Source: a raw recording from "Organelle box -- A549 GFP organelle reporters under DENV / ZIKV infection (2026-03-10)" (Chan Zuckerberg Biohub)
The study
Live human A549 lung adenocarcinoma cells, each well carrying one GFP-tagged organelle marker, were imaged in 3D every 6 h on a spinning-disk confocal, in two uninfected wells, a dengue-infected well and a Zika-infected well. The collection allows organelle and cell appearance to be compared across these conditions; nobody chose this field for what it shows, so it may be uneventful.

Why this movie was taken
It is one of 16 dengue fields (well C2) with this marker. Left: GFP-tagged H2BC21, a chromatin marker, as a maximum projection that may not span the cells' whole depth (gamma 0.7; brightest parts can saturate). Right: label-free phase of the same field, one plane. Scale 0.353 µm per pixel. There are only 3 frames, at 0, 6 and 12 h after the first; later frames had no cells in focus and were cut. Filming began a few hours after virus was added; exact delay and dose are not given. No channel reports which cells are infected. Cells can move, divide or detach unseen between frames. Bleaching, drift and focus are uncorrected. Fields of one well may overlap and are not independent replicates.

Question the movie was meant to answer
In a dengue-exposed well, do the number, shape, position or chromatin signal of nuclei, or the look of the cells in phase, change over 12 h, and how does this compare with uninfected and Zika fields?

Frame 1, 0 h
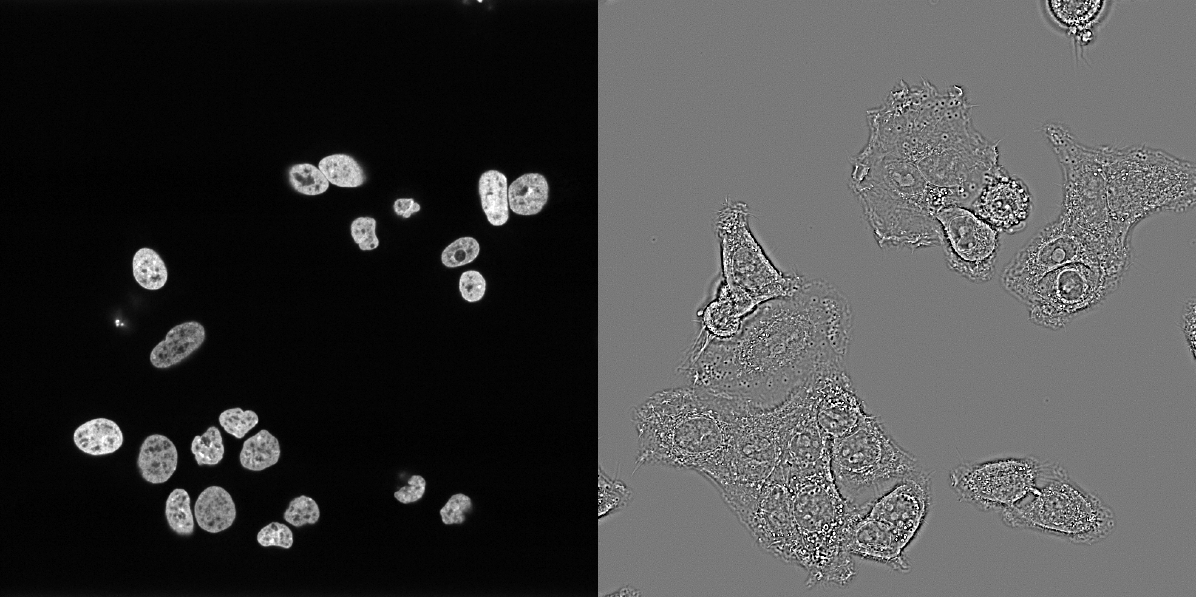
These are A549 lung adenocarcinoma cells, an epithelial line that spreads on the substrate and grows in cohesive islands. GFP-tagged H2BC21 is a core histone packed into nucleosomes, so its signal shows where chromatin lies and how densely it is packed. Dengue is an RNA virus that replicates in the cytoplasm on remodelled ER membranes, though in other work its capsid protein enters nuclei and binds core histones (PMC3164731), and NS5 becomes nuclear to a degree that differs between serotypes (PMC5021334). The series asks whether exposure alters nuclei, division, adhesion or survival. Infected cells cannot be singled out here.

At this first time point most cells are attached and in interphase. About 21 nuclei have smooth-edged, finely textured chromatin with dark holes, the larger ones probably nucleoli, which exclude histones; none of these nuclei shows condensed mitotic chromosomes. Spread cells keep broad, thin margins and contact their neighbours. Several nuclei are lobed or indented, which is common in this cancer line and not in itself evidence of virus.

A few cells look different. One rounded, granular cell beside the upper island has a small, misshapen nucleus. Another small rounded cell, beside the upper-left spread cell, shows only compact H2BC21 specks in a faint blurred glow. It is probably in mitosis, with most of its chromosomes lying above the imaged depth: in an uninfected field of this series, a rounded cell with the same specks was followed 6 h later by paired nuclei. Fragmented chromatin of a dying cell would look similar in one frame, so this is not settled.

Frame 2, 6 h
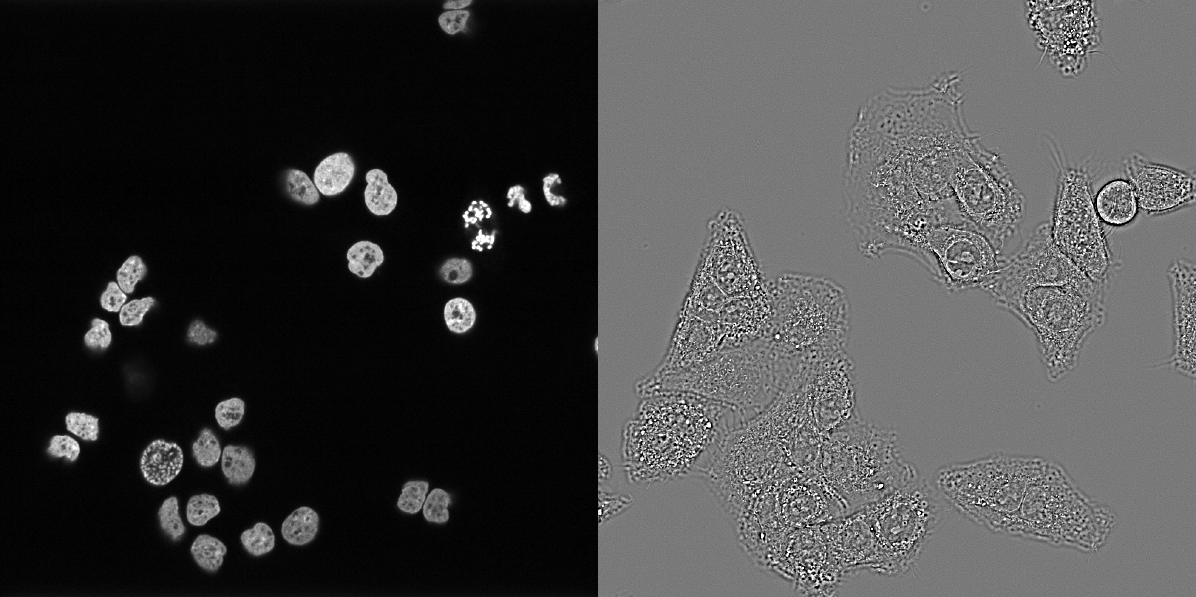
Over these 6 h the population went through a burst of division. In the right-hand island two intact nuclei have given way to four strongly condensed chromatin bodies: two joined clusters of bright H2BC21 beads, a compact lobed mass in a smooth, rounded cell, and a crescent. Mitosis probably explains them. The lobed mass and the crescent lie about 12 µm apart in touching cells, with the crescent's hollow facing away from its partner, as in telophase. The beads lie in a still-spread cell and look like chromosomes condensing before the cell rounds; an uninfected field of this series holds a very similar beaded nucleus in a spread cell. Apoptotic fragmentation can also give beads and crescents, but none of these cells blebs or breaks up in phase, and nothing ties the condensation to virus.

At the left, small nuclei now sit where fewer, larger ones lay. A pair replaces the lone oval nucleus at the lower left, and four nuclei occupy the place of one nucleus and the rounded speck-bearing cell, each of the four carrying about half the H2BC21 signal of the earlier nucleus. That fits two cells having divided, and makes the speck-bearing cell a mitosis rather than a death, though migration is possible. The large flat cell beside them now has one dim nucleus and a faint out-of-focus glow well apart from it, so its nucleus probably divided too. One round nucleus in the lower island has coarse, granular chromatin at an unchanged area of about 220 µm², probably prophase.

The granular cell beside the upper island is no longer rounded; a spread cell with a larger nucleus lies there, so if it is the same cell it was spreading, not dying. A thin margin now links the upper and right-hand islands.

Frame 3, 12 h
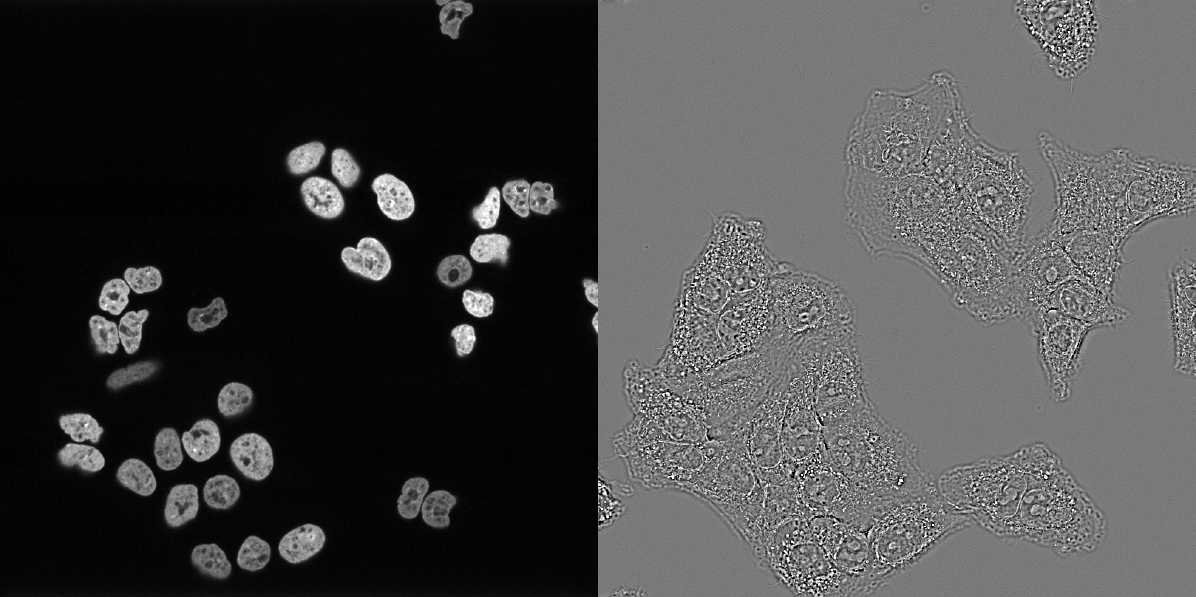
The cells kept dividing and spreading, and the right-hand island holds intact interphase nuclei where it had condensed chromatin. The four H2BC21 masses have given way to four whole nuclei at about the same places, and the rounded cell is gone, leaving flattened cells. Apoptotic fragmentation does not reverse, so this supports two mitoses, from two original nuclei to four. Brightness agrees: of the two original nuclei one was clearly brighter, and the four now form two bright nuclei where the bead clusters lay and two dimmer ones where the lobed mass and crescent lay, the dimmer two together carrying about the signal of the dimmer original. Dead cells detaching while neighbours moved in is not excluded, but would not readily give this pattern.

Just below, one round nucleus has become two smaller, bright ones, probably recent daughters. The upper island has three nuclei in place of two; its larger nucleus seems to have been replaced by two with about half its signal each. The granular nucleus of the lower island is replaced by an apparent pair, supporting prophase. In the large flat cell at the left, the second nucleus has come into focus as an elongated body.

The small lower-right pair of cells now touches the lower island, and the contact between the upper and right-hand islands has broadened, so growth and adhesion continue; open substrate still separates the left-hand cells from the upper island. No cytopathic effect is evident. That does not show that these cells are uninfected: in other work A549 cells that were all infected with dengue looked like mock-infected cells at 28 h (PMC3966871).

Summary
A549 cells hold to the substrate and their neighbours, grow and divide, while H2BC21 reports where chromatin lies and how tightly it is packed. At 0 h about 21 nuclei were in interphase, and one rounded cell showed only bright specks. By 6 h about 28 chromatin bodies lay away from the field edges. Four small nuclei occupied the place of one nucleus and the speck-bearing cell, so that cell was probably in mitosis with most of its chromosomes outside the imaged depth, not dying. The right-hand island held four strongly condensed masses, and a lower-island nucleus had coarse chromatin that suggested prophase. By 12 h about 32 nuclei were present and all again had interphase-like chromatin. Intact nuclei occupied the places of the condensed masses, two bright and two dim like the two nuclei they started from, so mitosis is much more likely than death there, though the 6 h gaps hide the transition. Cells also spread: the granular cell beside the upper island was no longer rounded by 6 h, the upper and right-hand islands touched by 6 h, and the lower-right pair touched the lower island by 12 h, while a gap remained between the left-hand and upper islands. Division and adhesion thus continued in this dengue-exposed population.

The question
The movie answers partly. Nuclear number rose from about 21 to 28 to 32 across the three frames, about 1.5-fold, probably mostly through division, although migration and changes of focus could contribute, and the two bead clusters counted at 6 h may be one nucleus. Three uninfected fields rose roughly 1.4- to 1.8-fold over the same 12 h, and one other dengue field and one Zika field about 1.3-fold, so this field lies within the control range. Chromatin changed locally and transiently, being condensed in a few cells at 6 h and interphase-like at 12 h; uninfected fields also hold beaded and condensed nuclei and rounded cells with specks. Median nuclear area dipped from about 150 to 120 µm² at 6 h and returned to about 145 µm², and irregular outlines were commonest at 6 h, as expected when many nuclei are new daughters; two uninfected fields also had their smallest nuclei at 6 h, or equally small ones at 6 and 12 h. Nuclear positions shifted as cells divided and spread. Phase shows fewer rounded cells and more contacts at 12 h, with no evident cytopathic effect. No dengue effect is visible, but one was not ruled out: few fields were compared, infected cells are unidentified, and elsewhere fully infected A549 cells showed no obvious change in morphology at 28 h (PMC3966871).

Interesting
First, at 6 h the two beaded chromatin clusters seem to lie in one spread cell, whereas the lobed mass lies in a rounded one. The beads resemble a nucleus in a spread, uninfected cell of this series that was followed by intact nuclei 6 h later, so they are probably chromosomes condensing before the cell rounds. Why they form two joined clusters is unclear: a lobed nucleus cut by the imaged depth, a late division or an abnormal one are all possible. Imaging every few minutes with a tubulin label and a caspase reporter would separate these.

Second, the two cells of the small island at lower right are separated by a sharp cleft at 0 h, but by 6 h their nuclei have moved from about 17 to 9 µm apart and stay so at 12 h, with only a thin line between the nuclei that could be their own edges. Their H2BC21 signals are nearly equal and low, so they may be sisters tightening their contact; a binucleate cell formed by fusion or failed cytokinesis is less likely. Confidence is low; a membrane label would test it.

Third, one right-hand-island nucleus keeps a single large round chromatin-free hole in all frames, matched by a round body in phase, probably a nucleolus, without visibly dividing. It may be in a long interphase or arrested. Confidence is moderate for persistence and low for arrest; fibrillarin and cell-cycle reporters would test both.

